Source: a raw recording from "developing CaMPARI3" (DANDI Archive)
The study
CaMPARI is a fluorescent calcium sensor that violet light converts permanently from green to red while calcium is high. Its fluorescence also dims reversibly when it binds calcium, the opposite sign to GCaMP. To develop CaMPARI3, the authors expressed CaMPARI1 and candidate variants in mice with viral vectors and compared them by two-photon imaging of living visual cortex.

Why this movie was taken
It is one of many recordings for that comparison, and may be uneventful. Living mouse phpV10-7 expresses CaMPARI1 variant 10 from a retro-orbitally injected PHP.N-capsid virus. Excitation 950 nm, depth 140 µm by the recording's name. Visual stimulation was given; its type and timing are not stored. Left: fluorescence, fixed contrast. Right: same area, fall below each pixel's 85th percentile in the clip, in noise units (1 black, 13 white), so dimming is white. Clip 0 to 59.6 s, 150 frames, 12 raw frames averaged in each (about 0.4 s apart), smoothed in time and space. A 172x172 px crop of a 512x512 field, enlarged 2-fold; crop and excerpt were chosen using the authors' traces, not at random. No scale; no motion or bleaching correction. Faint mottle is noise; movement, bleaching, stray light or vessel shadows can also show.

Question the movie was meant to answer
Does the sensor's fluorescence change during the recording, and if so where, when and for how long?

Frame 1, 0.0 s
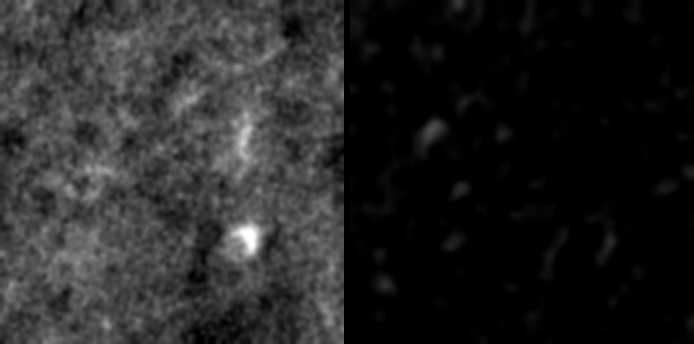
This is the upper cortex of a living mouse, at a depth that is probably upper layer 2/3 of visual cortex, where neuronal cell bodies sit in a dense felt of dendrites, axons and synapses (neuropil). The PHP.N virus, carried in by the blood, made these cells produce CaMPARI1 variant 10. When a neuron fires, voltage-gated channels admit calcium, which binds the sensor's calmodulin domain and dims it; pumps and buffers then clear the calcium and brightness recovers. An active cell should therefore darken for a second or more. The experiment asks whether cells do this during visual stimulation, and how strongly this variant reports it.

At this moment most of the tissue looks near rest. The sensor fills the neuropil diffusely, and one cell is far brighter, with a crescent of signal beside a dimmer region that may be its nucleus. A thin bright process lies nearby, probably a dendrite, and the dark gaps are probably vessels or weakly expressing cells. The dimming map holds only faint patches, the clearest in neuropil away from the bright cell. Thin streaks flanking that cell could come from slight tissue movement as easily as calcium, so no cell is yet convincingly active.

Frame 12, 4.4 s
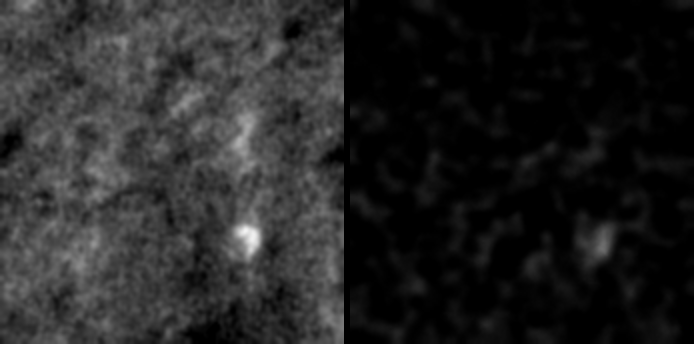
The bright cell may now be starting a calcium rise. After about 2 s in which nearly all the tissue sat at its bright baseline, the cell begins to dim faintly at 3.6 s and clearly by 4.4 s, and the dimming now covers the cell body rather than only its flanks. If this is activity, a burst of spikes has let calcium in and more CaMPARI molecules have switched to their dim, calcium-bound state.

Weak dimming also spreads through the surrounding neuropil, and the process above the cell looks fainter. Shared synaptic drive, perhaps from the stimulus, could do this, but so could a small shift in focus: the cell's crescent looks more compact, and a thin dark curve, possibly a capillary, has become easier to see. A calcium response should outlast this moment, then recover in place.

The earlier patches and flanking streaks faded within about 2 s, so they were probably noise or movement.

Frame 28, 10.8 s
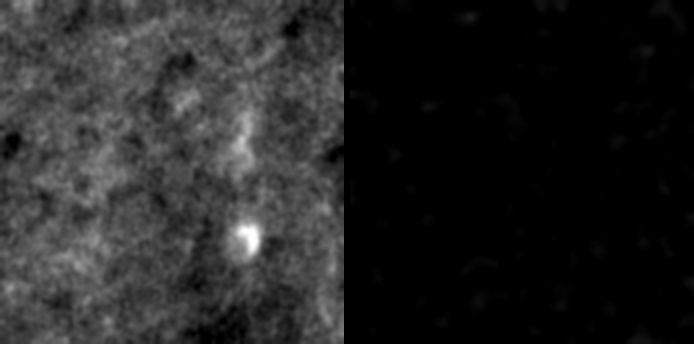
The bright cell has completed what is most simply read as one calcium transient. The dimming that began near 3.6 s was almost fully developed by 4.8 s, held as a plateau to about 6.8 s, was weaker by 7.6 s, lingered faintly to 10.0 s and is gone now, with the crescent fully bright again. At the plateau the cell had lost roughly a quarter of its brightness above the surroundings. Calcium probably entered during sustained spiking, then pumps and buffers lowered it and the sensor released its calcium. Several seconds of dimming could mean prolonged firing, slow unbinding, or both; the parent CaMPARI1 is known to release calcium slowly (PMC6202339), but the movie cannot separate them for this variant.

The full recovery argues against bleaching or photoconversion, which would leave a lasting loss. The focus shift I raised earlier now looks less likely as the main cause: the cell kept dimming in place as the weak surrounding dimming mostly faded. No neighbouring cell or process shows a comparable response, so strong activity was confined to this cell. Whether the stimulus drove it is unknown without its timing.

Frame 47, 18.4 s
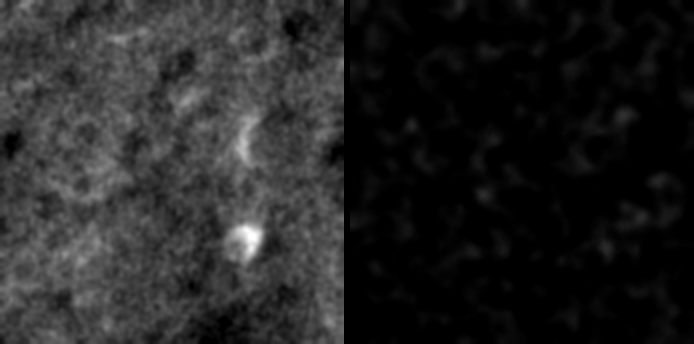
The bright cell stays near its resting calcium after its transient, with no second response of similar size. Faint dimming touches parts of the cell between about 12.4 and 15.2 s, but it is patchy, changes shape and is gone by 16.0 s. At its strongest, near 14.8 s, the loss is about half that of the first transient. A small calcium rise from a few spikes could do this, but so could slight movement across the crescent's steep edge, so I would not count it as activity. The crescent remains bright at 18.4 s, so the earlier recovery has held and lasting loss of sensor there remains unlikely.

Weak dimming scatters across the neuropil at 17.2 to 18.4 s without settling on any cell. The process above the bright cell looks thinner and more curved, so a small shift of the tissue probably contributes. Elsewhere, small dim spots persist within brighter neuropil; these may be nuclei or weakly expressing cell bodies, and their steadiness gives no sign of firing.

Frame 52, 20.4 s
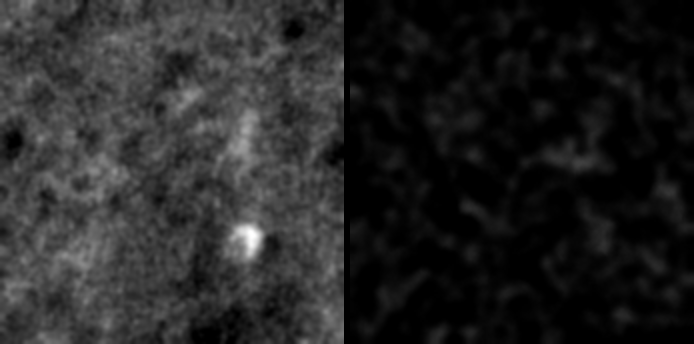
The tissue is quiet until 19.6 s, when almost no dimming remains, and then a weak, widespread dimming builds over the last two time points. It is strongest in the neuropil beside the bright process and along its lower part, and it just reaches the bright cell, whose crescent stays bright. Calcium entering many fine dendrites and axons under shared synaptic drive, perhaps from the stimulus, could dim the sensor this way without strong firing in any one cell body.

A small focus shift explains it at least as well. The process blurs and fades while a dark gap in the upper neuropil loses contrast and another near the tissue's edge becomes more compact; calcium should not alter vessels or unlabelled gaps. Similar fading of the process accompanied the bright cell's earlier dimming, so movement may have contributed more to that onset than I allowed. If this dimming is calcium, it should deepen or recover in place.

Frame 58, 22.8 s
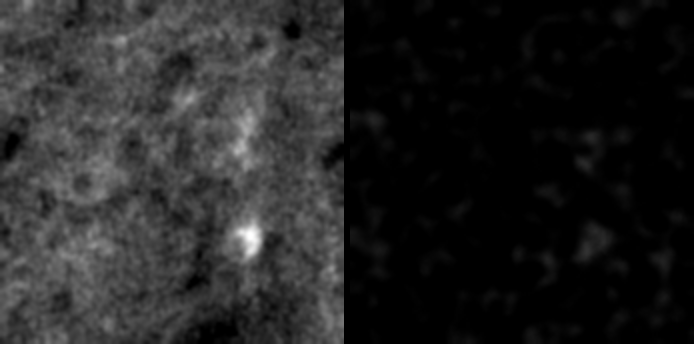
The bright cell may be having a small calcium rise while the surrounding neuropil returns to rest. Faint dimming lies over the cell body from 20.8 s, is most distinct at about 22.0 to 22.4 s, and remains at 22.8 s as the scattered dimming elsewhere nearly disappears. A few spikes could admit enough calcium to switch a small fraction of the sensor, and staying in place for about 2 s favours this over random noise. The dimming is only a little over half as deep as in the first transient, however, and the crescent stays bright.

Movement remains a serious alternative: the process sharpens at 21.2 to 21.6 s and then blurs, the crescent narrows, and the dark gaps at the tissue's edges lengthen, which calcium in neurons would not directly cause. The neuropil dimming raised at 20.4 s broke up and faded rather than deepening in place, so shared synaptic activity now looks less likely there.

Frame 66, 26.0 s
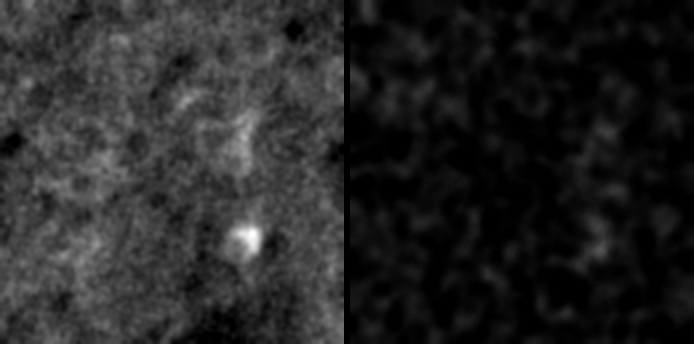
The bright cell returns to rest, and then the whole tissue begins to dim weakly. The faint dimming over the cell body shrinks to a spot at 23.2 s and is gone by 24.0 s. If it was calcium, a small load was cleared within about 3 s. The tissue stays near baseline through 24.8 s.

By 25.6 s weak dimming covers most of the neuropil, strongest around the process, and at 26.0 s it also reaches the bright cell, where the crescent's lower limb has faded. Synchronous synaptic input could raise calcium across many fine dendrites and axons before this cell fires, and the first transient also began with faint dimming in both. But such an even, field-wide fall could equally come from a focus shift or more blood absorbing light. The crescent changes shape and the process blurs, which favours movement. A second transient would have to deepen over the cell body as the surrounding dimming fades.

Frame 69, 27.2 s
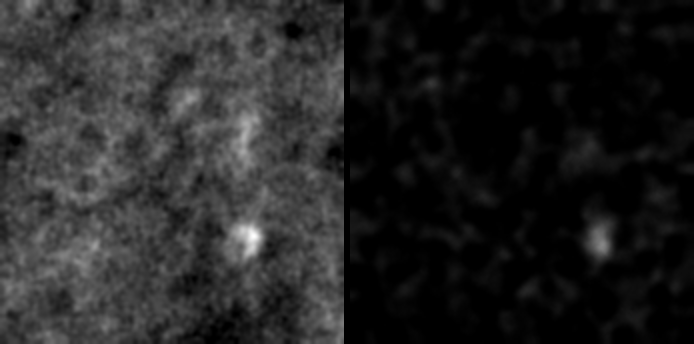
The bright cell is probably having a second calcium transient, because the condition I set at 26.0 s is now met. Dimming condenses onto the cell body by 26.4 s, then strengthens more slowly through 27.2 s as the scattered neuropil dimming fades. A new burst of spikes would do this: calcium enters through voltage-gated channels across the cell body, and a growing share of the sensor shifts to its dim state. The crescent is still visible because only some of its fluorescence is lost.

This weakens the idea that a field-wide focus change or blood absorption explains the whole event, though slight movement may still add to it, as a dark gap at the tissue's edge also changes shape. Faint dimming lingers around the lower part of the process, too weak to show that it belongs to this cell or is active. The onset comes about 22 to 23 s after the first, but two events cannot establish a stimulus rhythm.

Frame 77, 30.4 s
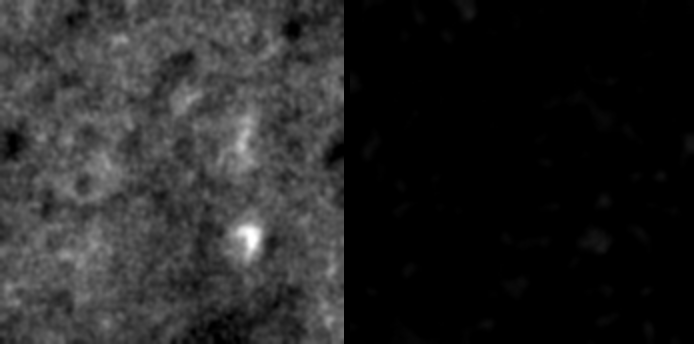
The bright cell sustains its second calcium rise, about 3 s in all, and then recovers. Dimming stays on the cell body at similar strength through 29.2 s, weakens by 30.0 s and is nearly gone at 30.4 s, with the crescent fully bright again. Its loss, about a quarter of the cell's brightness above the surroundings, matches the first transient. Continued spiking probably kept calcium entry in balance with removal; once firing slowed, pumps and buffers prevailed and the sensor released its calcium. If so, this faster recovery than after the first transient suggests that slow unbinding alone did not set the earlier, longer tail.

A weak spot of dimming on the process above from 28.4 to 29.2 s also recovers with the cell. It is about as strong as the strongest scattered neuropil patches, and no connection is visible, so it does not show that the process is a dendrite sharing this activity. The scattered neuropil dimming vanishes at the same time, while the crescent and a ring-like profile in the neuropil become clearer. A return of focus may therefore have speeded the apparent recovery, so its timing is not a clean measure of calcium clearance.

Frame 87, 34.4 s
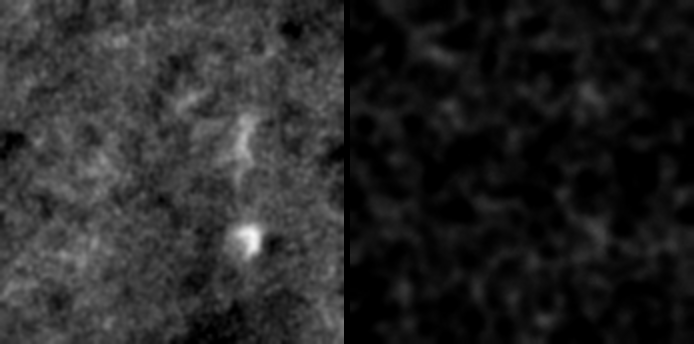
The bright cell stays near its resting calcium for most of this interval, so the second recovery has held, again without lasting loss of sensor. Faint dimming crosses the cell body at about 31.6 to 32.4 s, little stronger than the scattered neuropil patches around it, and is gone by 33.2 s, so I would not count it as firing.

At 34.4 s weak dimming spreads across most of the neuropil, slightly stronger near the top of the process and at the cell's edge. The crescent still stands out, but the cell as a whole has slipped by about an eighth of its brightness above the surroundings, so a calcium rise may be starting. Shared synaptic input to fine dendrites and axons could precede it, and a similar spread preceded the second transient, but the one at 20.4 s was followed by at most a weak, doubtful rise in the cell. Tissue movement is a strong rival: a small sideways shift begins here, the ring-like profile, probably a weakly expressing cell body around its nucleus, lost its outline from about 32.4 s without matching dimming, and the process has changed shape. Only dimming that settles on the cell body would suggest a third transient.

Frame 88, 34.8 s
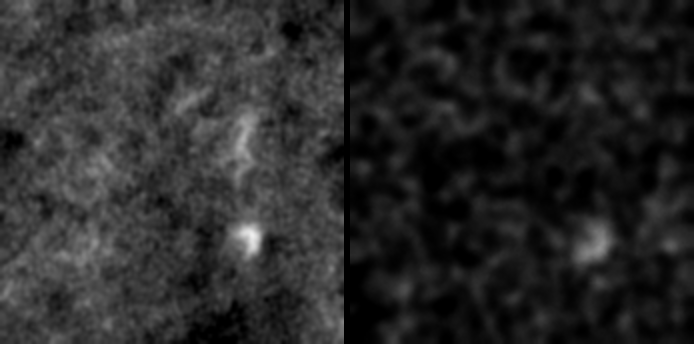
The bright cell may be starting a third calcium rise. Within about 0.4 s, the weak dimming at its edge has strengthened and settled over the cell body, the sign I asked for at 34.4 s. A new burst of spikes would open voltage-gated channels and load the cytoplasm with calcium faster than pumps and buffers remove it. The dimming is curved much like the cell's crescent, as expected if the sensor there is losing brightness; the crescent is thinner but still visible, so the loss is partial.

The neuropil is dimming too, and more strongly than at 34.4 s, but evenly and far less than the cell. The process above dims only as much as this background, so any distinct response is so far confined to the cell body. Shared synaptic input, more blood absorbing light or a small tissue shift could cause the even component. A shift could also thin the crescent, and one time point cannot exclude it; calcium should keep the cell dim for a second or more. If real, this onset comes only about 8 s after the second, which argues against a regular 22 s rhythm.

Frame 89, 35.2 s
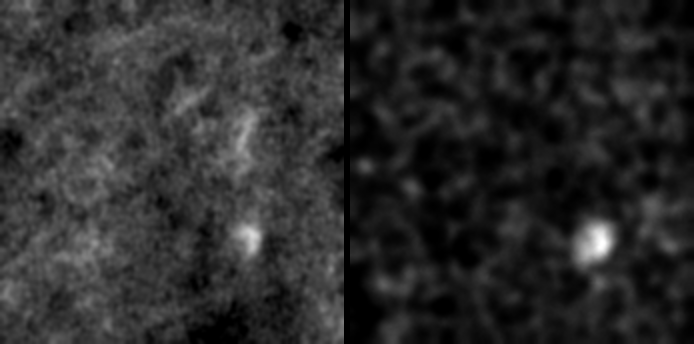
The bright cell is now very probably in a third calcium transient, as its calcium keeps climbing. Its loss of brightness grows by about half within 0.4 s, and the dimming fills in from a curved band to a rounded, soma-sized patch, while the crescent loses brightness in place. Calcium is probably entering through voltage-gated channels during a burst of spikes faster than pumps and buffers remove it. This build-up is steeper than the second event's, which suggests denser firing, although smoothing in time blurs the true onset.

Dimming is strongest along the crescent, where the sensor is most abundant, so this need not mean calcium is highest there. Its spread over the supposed nucleus could come from cytoplasm above or below it.

The neuropil and process also dim, and the even fall across the tissue is the largest so far, about 5% against about 15% in the cell. Blood absorption, shared input or the tissue shift under way may add this part. The sideways shift is less than half a pixel of the original recording, far too small to empty a cell body. The dark gaps largely hold their places, so focus is a weaker explanation for the cell's excess loss; its peak and recovery are still to be seen.

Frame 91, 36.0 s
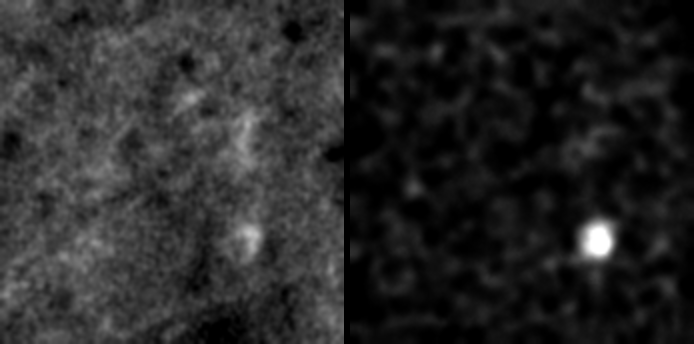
The bright cell is in a clear third calcium transient, and calcium in its cell body is still rising or near its peak. Dimming grew most steeply up to 35.6 s, then its strongest zone widened to fill most of the soma by 36.0 s, while the crescent lost more brightness but stayed visible. The cell has now been dim for over a second, as I required at 34.8 s, so calcium entry during a sustained burst of spikes is still outpacing or matching its removal. The map has reached its ceiling over the soma, so the true peak cannot be read from it.

The surrounding neuropil moves closer to rest as the cell dims further, which argues strongly against a focus shift or blood absorption as the main cause. The dimming also loses its lower flank and becomes rounder, so slight movement may have shaped its earlier outline. Faint patches near the process and below the soma are no stronger than noise, so spread into dendrites is not shown.

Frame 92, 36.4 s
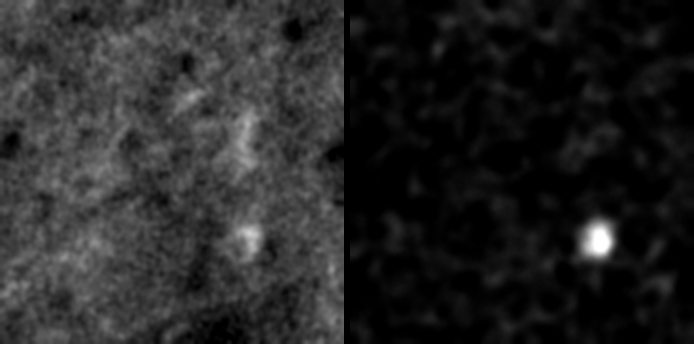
The bright cell's third transient has reached its plateau and may be starting to decline, so calcium removal has probably caught up with entry as spiking eases. The zone at the map's ceiling shrinks slightly, giving way first on the side of the supposed nucleus and holding along the crescent, and the crescent itself looks marginally brighter. Because smoothing blends neighbouring moments and the change is small, one step cannot establish recovery. The uneven retreat need not mean that calcium clears faster on one side: where sensor is sparse, the same fractional loss gives a weaker signal and drops below the ceiling sooner.

The surrounding neuropil quiets further while the soma stays strongly dim, which keeps the response confined to this cell. A faint patch near the process persists from 36.0 s, but it is barely above the background mottle and does not connect to the soma, so dendritic calcium remains unshown.

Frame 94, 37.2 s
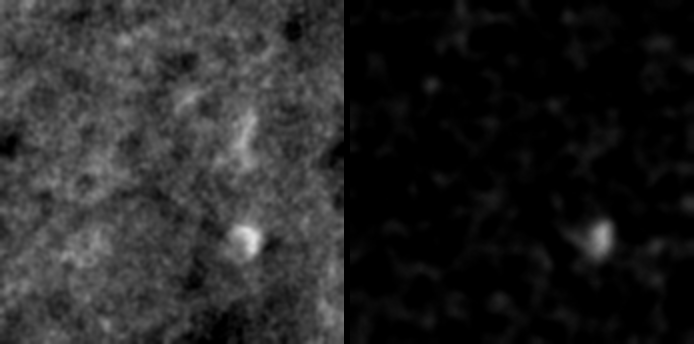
The bright cell is now clearing calcium from its third transient, which confirms the decline I only suspected at 36.4 s. Its dimming falls below the map's ceiling across nearly all of the soma by 36.8 s and drops to roughly half the ceiling by 37.2 s, while the crescent brightens in place. Spiking has probably slowed or stopped, so pumps and buffers now outpace calcium entry and the sensor returns to its bright, calcium-free state. The remaining dimming lies mostly along the crescent, where abundant sensor makes a small fractional loss easiest to detect.

A faint tail extends from the soma on the side opposite the crescent, emerging at 36.8 s and clearer at 37.2 s. It could be a proximal dendrite still holding calcium, but no matching process is visible. Slight movement is at least as likely, because the upper dark gap broadens and the ring-like profile reappears at 37.2 s; a focus change may also exaggerate the recovery's speed.

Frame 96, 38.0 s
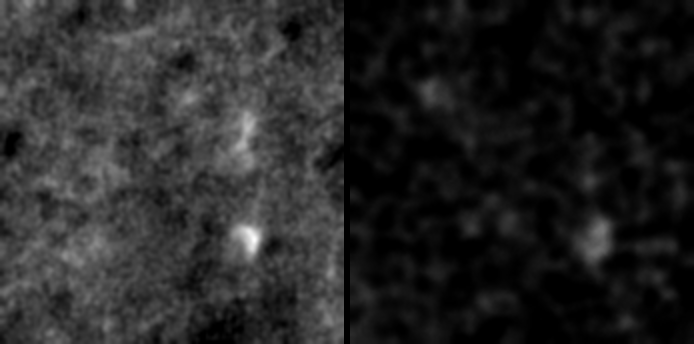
The bright cell has cleared only part of the calcium from its third transient, and its calcium may already be turning upward. Its dimming falls again to a low point at 37.6 s, then strengthens slightly by 38.0 s while spreading toward the supposed nucleus. Even at the low point the loss is not far short of that in the first two transients, so the sensor is far from rest. Late spikes may be adding calcium faster than pumps and buffers remove what remains.

Movement or blood absorption could also contribute to this turn: weak dimming rises across the neuropil, the ring-like profile blurs and the edge gaps change shape. The crescent is narrower yet bright, which also fits a focus change. The tail fades into the broader patch, so it gives no good evidence of a calcium-filled dendrite.

A faint strand now appears between the soma and the process above, so the process may be this cell's dendrite after all, though continuity is unproven. A small patch in the upper neuropil strengthens steadily from 37.2 s; local activity is possible, but no cell body is recognisable there.

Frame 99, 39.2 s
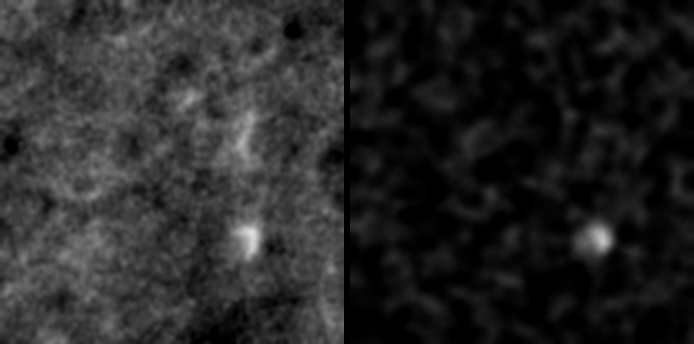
The bright cell's calcium rises again before it has fully cleared the third transient. Dimming over the soma strengthens from 38.0 s to a peak near 38.8 s, then nearly levels off by 39.2 s, while the crescent loses brightness. A further burst of spikes has probably reopened voltage-gated channels and added calcium to what remained. The load looks smaller than at 36.0 s, since the map stays below its ceiling, but the loss slightly exceeds that of either of the first two transients.

The edge gaps still shrink or change shape, so small movements continue. However, the ring-like profile returns as the soma dims, whereas at 37.2 s it returned as the soma recovered, so focus alone does not explain the cell's signal. The surrounding neuropil stays weakly and evenly dim throughout, rather than at rest. It changes little while the soma dims further, so a field-wide cause such as blood absorption can account for only a small part of the cell's loss.

The small upper neuropil patch fades into the mottle without revealing a cell body, so local activity there is not supported. The strand toward the process stays faint and shows no matching dimming.

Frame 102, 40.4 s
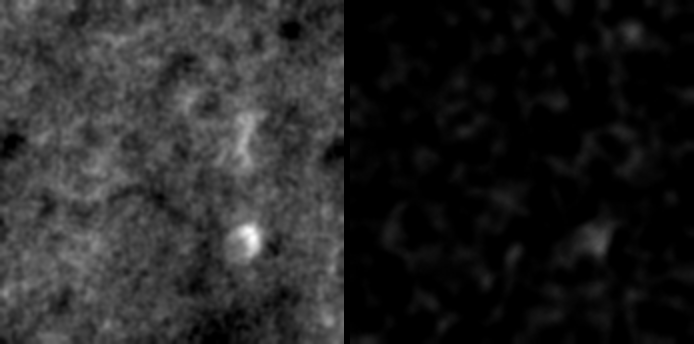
The bright cell is now clearing the calcium from its renewed rise, so that rise was a brief second load rather than the start of a longer plateau. Its dimming eases slightly by 39.6 s and then falls steadily through 40.0 s to 40.4 s, when somewhat more than half of the loss at 39.2 s remains, while the crescent brightens in place. Spiking has probably slowed, letting pumps and buffers outpace entry and the sensor release its calcium.

Tissue movement may distort this recovery. From 40.0 s the soma looks rounder, the thin dark curve, possibly a capillary, reappears and the edge gaps change shape, so the fall is not a clean clearance rate. Yet that curve also sharpened at 4.4 s as the cell dimmed, so focus alone still does not explain the signal.

The remaining dimming is wedge-shaped, with a tail opposite the crescent as at 37.2 s. Its return alongside movement favours displacement over a calcium-filled dendrite. The weak dimming of the surrounding neuropil eases over the same interval.

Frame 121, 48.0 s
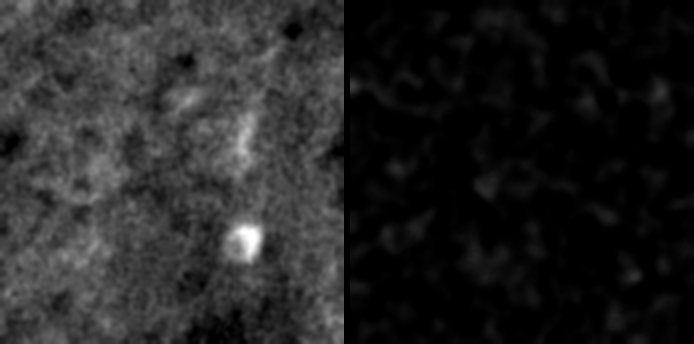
The bright cell finishes clearing its last calcium load and then stays near rest. Dimming over the soma is gone by 41.6 s, about 2 s after the renewed rise began to ease, and none settles there again through 48.0 s. Spiking has probably fallen to a level that pumps and buffers can offset, leaving the sensor mostly calcium-free. The crescent is at least as bright as before the third transient, so even the strongest response left no visible bleaching or photoconversion.

This quiet period also tests movement. The process bends and blurs, and a dark gap in the upper neuropil becomes compact by 48.0 s, yet the soma does not dim. Shifts of this size therefore seem unable to produce the large third response, although they could still account for weak, brief signals.

The neuropil is quietest at 45.6 to 46.8 s. The faint scattered patches at 48.0 s lie off the soma and match no recognisable cell.

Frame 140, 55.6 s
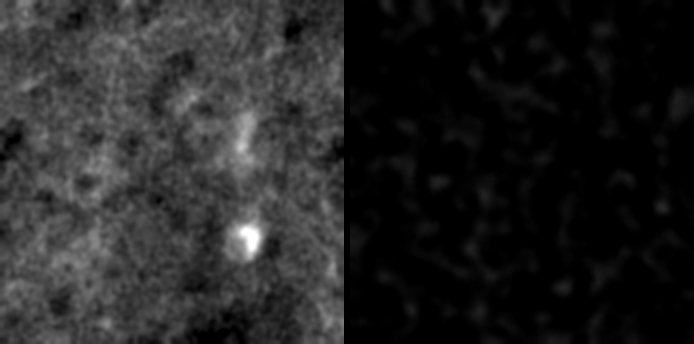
The bright cell stays near resting calcium throughout, so it has now been quiet for about 14 s since its last load cleared. No dimming settles on the soma, and the crescent is still fully bright at 55.6 s. The cell has probably stopped firing in bursts, leaving pumps and buffers to hold calcium low and most of the sensor calcium-free. Isolated spikes could still occur, because they may dim this variant too little to rise above the noise. Sparse, irregular firing is common in upper-layer cortical neurons, but without stimulus timing this silence cannot be tied to the absence of a stimulus.

Faint neuropil patches come and go in new places. One branched patch beside the process at 53.2 s is gone by 54.4 s and does not follow the process, so I would not count it as dendritic calcium. The crescent changes shape and the ring-like profile sharpens without somatic dimming, again showing that small shifts alone do not reproduce the strong third response.

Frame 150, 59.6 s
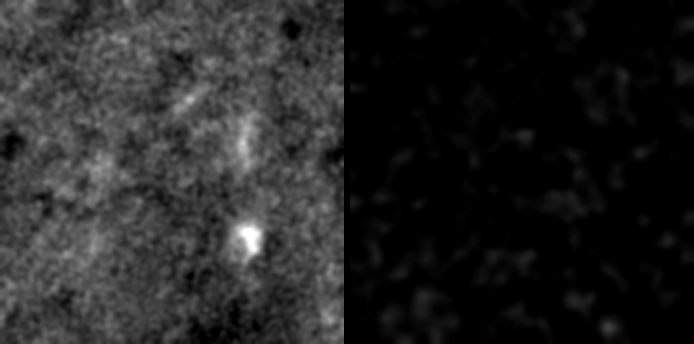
The bright cell ends the recording near resting calcium, about 18 s after clearing its last load. Weak dimming spreads through the neuropil at 56.4 to 56.8 s, and the cell slips by less than a tenth of its brightness above the surroundings, but no distinct patch settles on the soma and both recover by 58.4 s. Brief synaptic drive to fine dendrites and axons could cause it, though movement, blood absorption or noise is as likely.

A slanting process, probably a dendrite or axon, sharpens from a blur by 58.4 s, while the process above the cell shows a forked lower end and then blurs by 59.6 s. The ring-like profile also fades, so the tissue is probably shifting through focus; a calcium change would not add structure.

Overall, this sensor does report change, convincingly in only one cell: transients at about 3.6 to 10 s, 26 to 30 s, and 34.4 to 41 s, the last with two peaks and the strongest. All recovered without visible lasting loss. Irregular burst firing is the simplest explanation, but a link to the stimulus remains untested.

